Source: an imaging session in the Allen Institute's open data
# A motor cortex cell that fires as water comes near, and so helps to keep it away

One neuron in this mouse's motor cortex burst when a water spout came within a few millimetres of reach. For a while that did no harm. The spout was steered by the pooled activity of this cell and its neighbours, more activity brought it closer, and every trial ended in a drink. Then the rule was turned upside down, so that only a lull moved the spout. Lulls were scarce, and the cell now added a brake, applied just as success came close. The spout crept in and stopped short on most trials, and in 14 minutes the circuit found no way out.

The failure is informative. A slow spout pulls apart events that normally fall within one second, and shows which cells follow the nearness of water and which wait for the drink itself.

## The circuit and the task

The cells are excitatory neurons in upper layer 2/3 of primary motor cortex, 125 µm below the surface, in a head-fixed female mouse nearly 11 months old. They carried the calcium indicator jGCaMP8s, which brightens when a cell fires. A microscope read 239 cell-sized sites about 19 times a second in a field 625 µm wide. Of these, 189 gave clear, low-noise calcium events and are called cells here. Responses are given as percentages of resting fluorescence.

On each trial the spout, or port, withdrew to 10 mm from the drinking position and a tone sounded. Neural activity then drove the port back in half-millimetre steps. If it arrived within 10 seconds, a lick released water. In the published form of this brain-computer interface, a single neuron drives the port, and mice raise that neuron's activity within tens of trials (Daie and colleagues, bioRxiv, 2026). Here the driver was a weighted sum over all 239 sites, with both positive and negative weights.

The session had four parts. In 23 opening trials the sites apparently lay off the cell bodies: only 9 showed clear calcium events, against 114 in an equally short stretch later. There followed 40 trials on cells under the original rule, 72 under the reversed rule, and 20 with the reversed rule eased. All measurements below come from this one session.

## 1. The circuit did not learn to lower its summed activity

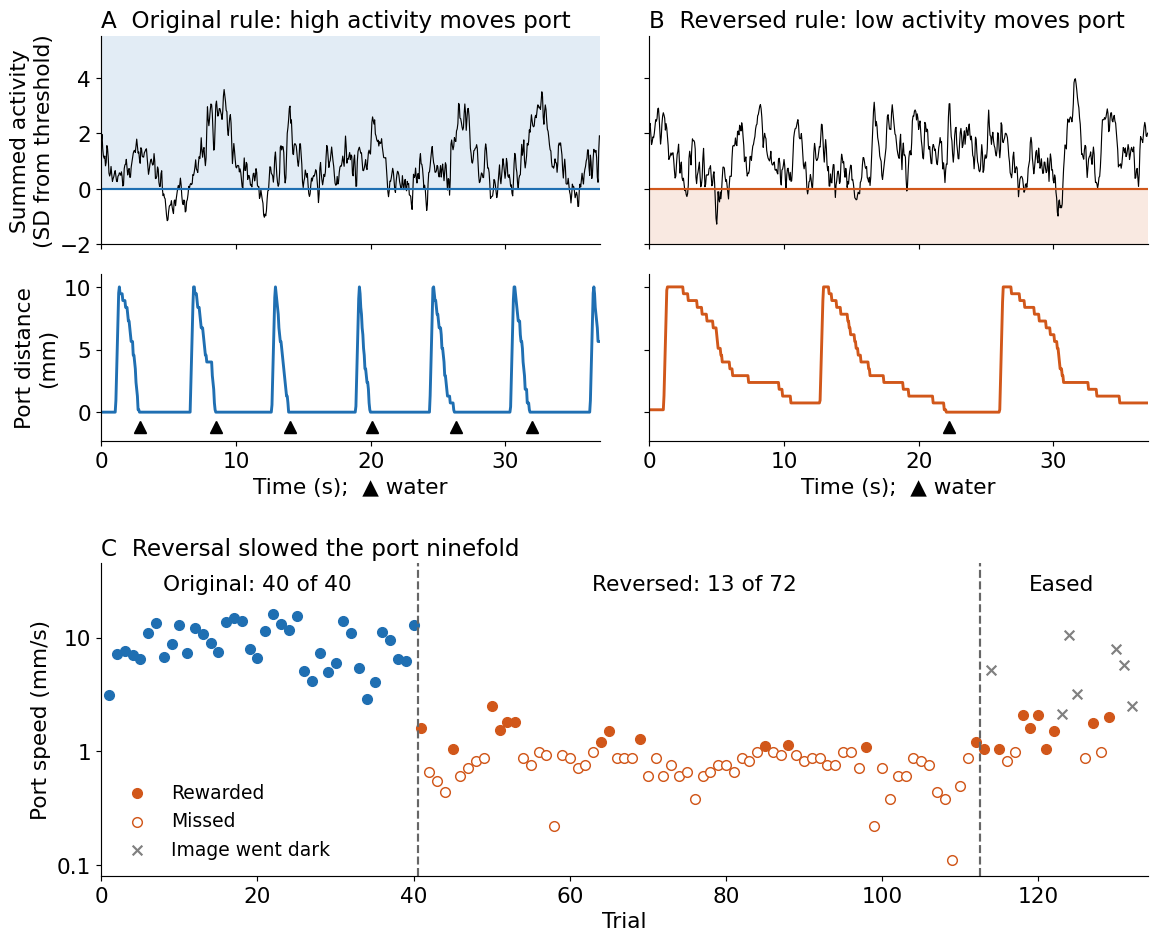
Under the original rule the port arrived on 40 of 40 trials, in a median of 1.25 seconds. This asked little of the cells. Their sum was high enough to drive the port during 77% of trial time, and it was above that level almost as often, 75% of the time, while the mouse was drinking.

The second rule appears to be the first with its sign flipped. The weights were not saved, so they are estimated from the way the port followed the cells. Weights taken only from the reversed trials, then inverted, correctly ranked moments with and without drive in the original trials 87% of the time. Shuffled weights managed 57%. The threshold stayed at nearly the same level, but the port now moved below it, and needed a 2.3 times larger excursion to reach full speed. The new task was therefore harder as well as opposite.

The sum stayed mostly on the high side. It drove the port during only 21% of trial time, and mean speed fell from 7.6 to 0.8 mm/s. Just 13 of 72 trials succeeded: seven, four and two in successive thirds. Speed, if anything, declined (p = 0.06). The whole field was also 7% brighter than before the reversal, even in mid-drink, and gained another 2% as the focus drifted. That pushed the sum the wrong way and could have hidden an improvement.

The apparent recovery at the end is not evidence of learning. The threshold had been eased, and on seven trials the image went dark, which the reversed rule treated as perfect silence and rewarded. Of the other 13 trials, nine succeeded.

Work in monkeys offers one possible reason for the failure. Within a day, motor cortex adapts to a new interface mainly by reusing activity patterns it already has, whereas new patterns take days (Sadtler and colleagues, 2014; Golub and colleagues, 2018; Oby and colleagues, 2019). A sustained lull while water approaches may not have been in this circuit's repertoire. With less than one reward a minute, it also had little to learn from.

## 2. The whole field swells during the approach and subsides during drinking

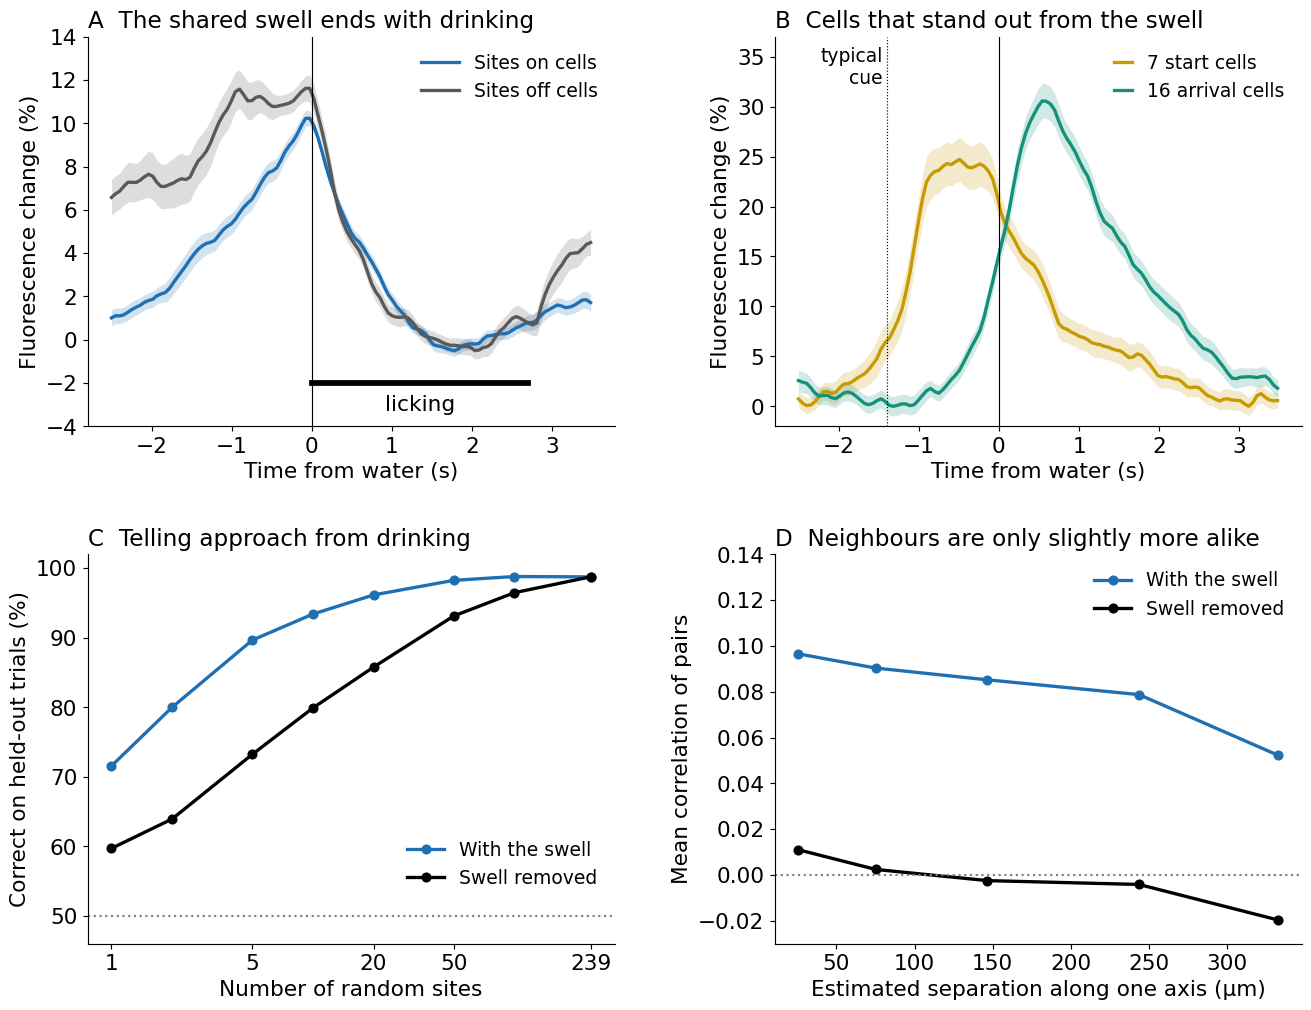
Under the original rule, the largest shared signal was a field-wide swell (panel A). It climbed steeply as the port withdrew, slightly ahead of the tone, and peaked at the moment of water. It fell halfway in 0.5 seconds and reached bottom about 2 seconds after the water. The typical site was 8% brighter at the end of the approach than in mid-drink, and the difference had this sign on all 40 trials. Measured brain movement predicts a swing of at most about 1%. So this patch of motor cortex was at its dimmest while the tongue was licking seven times a second. Because brightness itself moved the port, the task may exaggerate the peak: on the 13 rewarded reversed trials the difference was 4%.

The swell seems not to need cell bodies. In the opening trials, with the sites apparently off the cells, it measured 11% and appeared on all 21 rewarded trials. Those trials had their own threshold and took a median of 4.6 seconds, but their success suggests that the surrounding tissue could run the interface. Even with the sites on cells, the swell supplied about two-thirds of the sum's swing between approach and drinking.

The source is probably the neuropil, the mesh of axons and dendrites between cells. In visual cortex, neuropil is known to respond more reliably than nearby cell bodies and to fluctuate together over at least 200 µm (Lee and colleagues, 2017). My guess is that the swell reflects a general state of effort or alertness, perhaps with limb or whisker movements, that ends when the mouse settles to drink. There was no video or pupil record to test this.

## 3. Beneath the swell, a few cells mark the start and a few the arrival

Taken at face value, 151 sites preferred the approach to drinking and only 13 preferred drinking. With the swell subtracted, the split was 46 to 33, but removing a field-wide signal is bound to even the count. Taken together, the cell bodies did share the swell's preference. They fired large calcium events twice as often in the last second of the approach as in mid-drink, 2.0 against 1.0 per cell per minute, and the approach led on 35 of 40 trials.

Two small groups stood out with responses of their own above 10% (panel B). Seven start cells rose by an average of 22% at the beginning of the trial. They were halfway up about 0.1 seconds after the tone, and may have been responding to the port's withdrawal a quarter of a second before it. Sixteen arrival cells rose around the first lick and peaked about half a second later, as the field around them was fading. The two strongest rose by 79% and 97%. The brain shifted about 3 µm at the same moment, and only about half of the 16, including those two, stayed above 10% after allowing for it. One cell belonged to both groups, so together they make up 12% of the cells. Time-shifted recordings yielded fewer than one cell per group on average, and cells chosen on half the trials responded similarly on the other half.

These two kinds of signal differ in how easily they can be read (panel C). With the swell included, five random sites told approach from drinking on 90% of held-out examples. Without it, five sites reached 73%, and about 50 were needed to reach 93%. Yet the three best cells alone reached 92%. The circuit thus combines a small signal present nearly everywhere with large signals in a few cells. A plausible arrangement is that broad input reaches the whole layer, while local inhibition lets only the most strongly driven cells fire much.

## 4. The slow port separates nearness from drinking

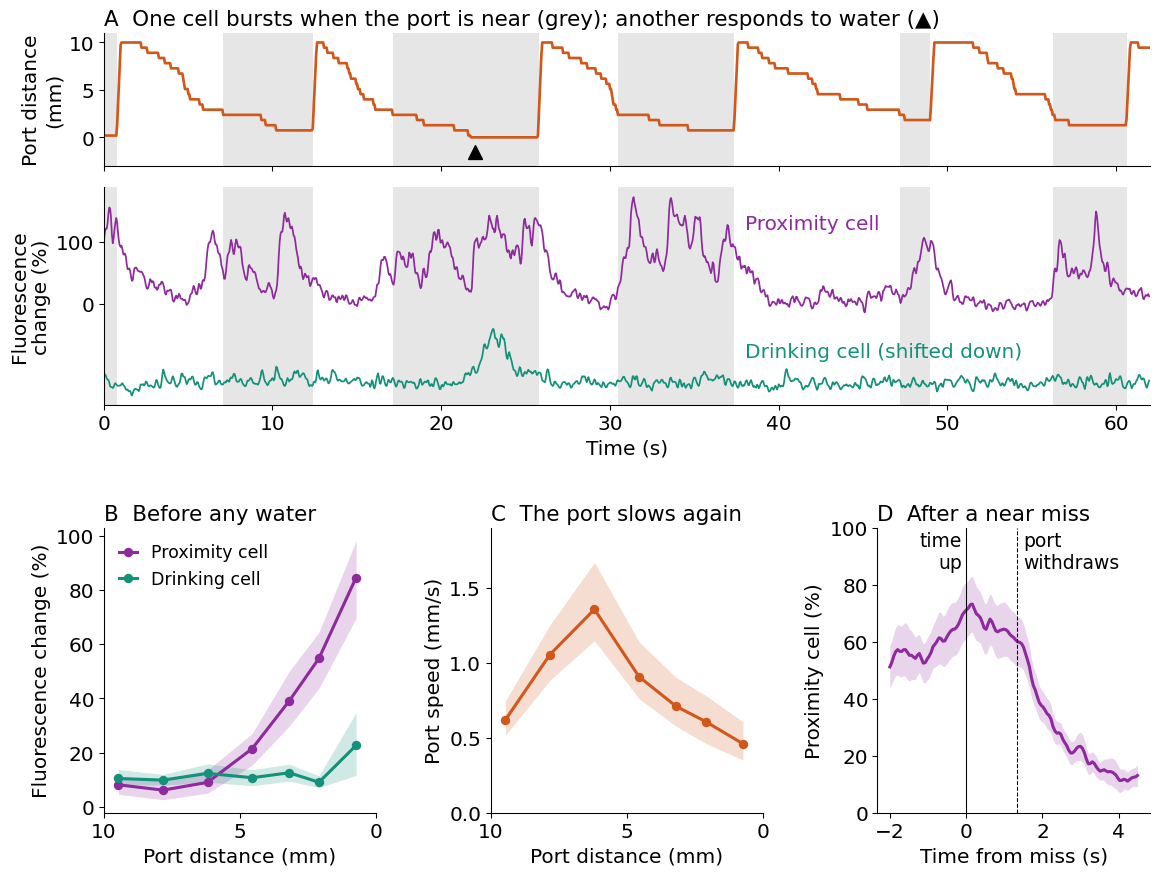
Under the original rule, the two strongest arrival cells looked alike. Both rose within 0.2 seconds of the water and peaked half a second after it. Under the reversed rule the port often lingered just out of reach, and they parted company (panels A and B).

One, the proximity cell, averaged 8% while the port was more than 5.5 mm away and 68% when it was within 2.4 mm. These values exclude all moments near a lick contact or a reward. The difference was undiminished when near and far positions were compared at the same time into the trial, so the cell was not simply counting seconds. The other, the drinking cell, barely changed, from 11% to 15%. It still rose by more than 100% when water came.

At matched times into the trial, 13 cells rose by more than 10% with a near port, and nine fell by as much. The 13 included eight of the 16 arrival cells but only five of the other 173 cells. Up to half of the cells that had seemed to report reward could therefore be engaged without it. The single most informative cell told a near port from a far one with 84% accuracy on held-out trials. All 239 sites together reached 88%.

The end of a failed trial suggests that the near port holds this activity up (panel D). When time ran out, the port stayed in place for another 1.3 seconds. The proximity cell stayed active too, and subsided only once the port withdrew. No cell responded detectably to the timeout itself.

The cause could be touch, expectation or movement. In the published apparatus, a pole on the port lets the whiskers sense its distance. But the proximity cell fired in bursts, and these coincided with brain shifts of a few micrometres (correlation 0.66), as would happen if the mouse worked its jaw or licked the air. My best guess is that the cell takes part in reaching for the port with the mouth.

The bursts are unlikely to be mere image motion. They rose fast and decayed more slowly, as calcium events do, and about 60% of the near-far difference remained after allowing for the shifts. Only five of the 13 cells passed that stricter test, however, so the size of the group is uncertain.

## 5. Under the reversed rule, the proximity cell became a brake

The proximity cell happened to be the largest single contributor to the sum, supplying about 17% of its variance, and its weight was positive. Under the original rule its burst came too late to matter much. After the reversal it closed a negative feedback loop: a lull brought the port near, the near port recruited the cell, and the cell helped to end the lull.

The port's path fits this (panel C). It gathered speed to 1.4 mm/s at about 6 mm from the goal, then slowed to 0.5 mm/s over the last 2.4 mm. The slowing began where the cell's activity began to climb. About 0.5 mm/s of the drop remained at matched times into the trial (95% interval 0.25 to 0.83). Of the 59 misses, 34 ended within that last stretch, though a port this slow would often run out of time there anyway.

In a replay of the recorded activity, holding this one cell at its far-port level over the second half of the track turned 7 to 14 of the 59 misses into hits, depending on how the weights are estimated. At best, that would have doubled the rewards. No other site rescued more than five, and the typical site none. The replay cannot include how the mouse would have reacted.

The brake was not the main problem. Most misses remained in the replay, and in one run of ten trials the cell was almost silent, yet all ten were missed. The port was also slow at the very start of the track, so speed did not fall steadily with nearness. The rest of the population cancelled up to half of the cell's push on the sum, and the net push was no longer statistically clear after allowing for brain movement.

Nor did the circuit release the brake. With the port near, the cell averaged 56%, 59% and 75% in successive thirds of the reversed trials, with no significant trend. One possible reason is that this cell was also strongly active at the rewards. A learning rule that strengthens whatever fires around reward would protect the very response that was delaying it.

## 6. The circuit starts a trial differently after a drink

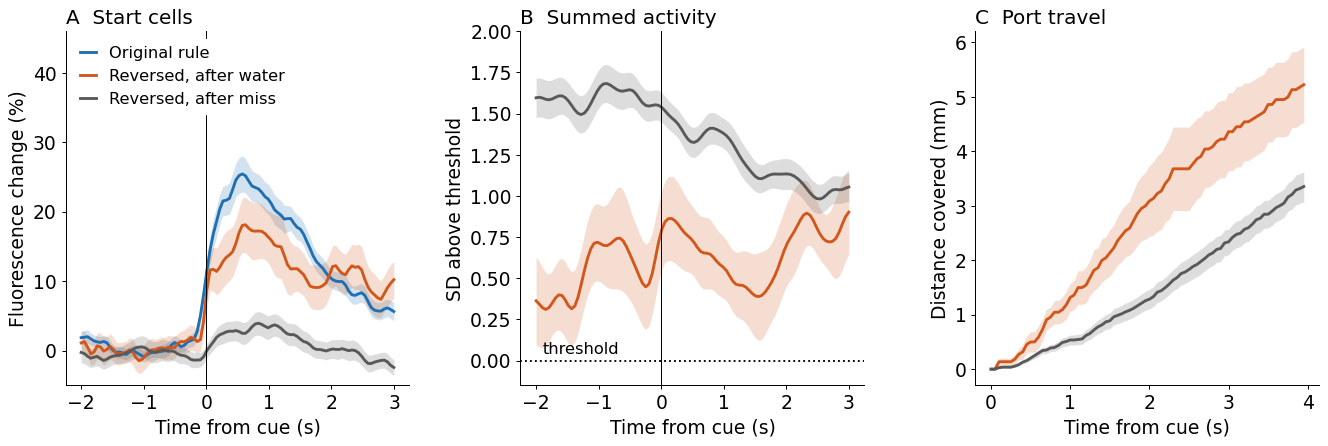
The reversed trials began in two different states. After a drink, the background was about 4% dimmer before the tone than after a miss, and the sum sat about one standard deviation closer to threshold (panel B). Quiet was now useful. The port covered the first two seconds at 1.6 mm/s after a drink and 0.7 mm/s after a miss (panel C; p = 0.03), although without three consecutive fast trials the speed after a drink was only 1.0 mm/s. Success followed 4 of 12 drinks and 8 of 59 misses, a difference too small to trust.

The start cells depended on the previous outcome too (panel A). They rose by 15% after a drink, not far below their original 22%, but by only 3% after a miss (p = 0.001). The tone was the same. The contrast held between neighbouring trials, so slow drift does not explain it. It also held after near misses, when the port withdrew almost the full distance. A higher starting level after misses accounts for less than half of it.

These cells therefore seem to mark a switch from drinking back to trying, more than the sound itself. After a miss the mouse may never have stopped trying. Water, licking and a longer pause all came together, though, and any of them could be the reset.

A drink did not restore the early swell. About a second after the tone, the field had stood 6% above its pre-trial level under the original rule. In reversed trials that followed a drink, it stood at zero. This looks like adaptation, but it also stood near zero in the slow opening trials, before any reversal. The early swell probably goes with a fast-approaching port, whatever the rule.

## 7. Neighbouring cells are only slightly more alike

Cell positions were not saved, but the order in which sites dimmed when the image went dark gives a rough position along one axis, if the sites were evenly spread. Among 137 sites that could be placed, pairs less than 50 µm apart on that axis had a mean correlation of 0.10. Pairs more than 300 µm apart had 0.05 (second figure, panel D; p = 0.002 for the decline), though that value depends on a few outlying sites. With the swell removed, the decline was more consistent, from 0.01 to −0.02.

The timing of a cell's activity within the trial showed no clear relation to separation. At this coarse resolution, cells with different roles appear intermingled, with a weak local tendency to fluctuate together that shared input or shared neuropil could explain. A single axis understates true distances, and would miss small clusters.

## What this suggests

A cell that drives an interface keeps its other jobs. In this field, cells went on responding to the start of a trial, to a nearby spout and to a drink, and the interface fed those responses back into the spout's movement. Under one sign they were helpful or harmless. Under the other, at least one of them resisted success. Whether this circuit could have silenced its proximity cell over days, or offset it with others, is beyond what 14 minutes in one mouse can show.

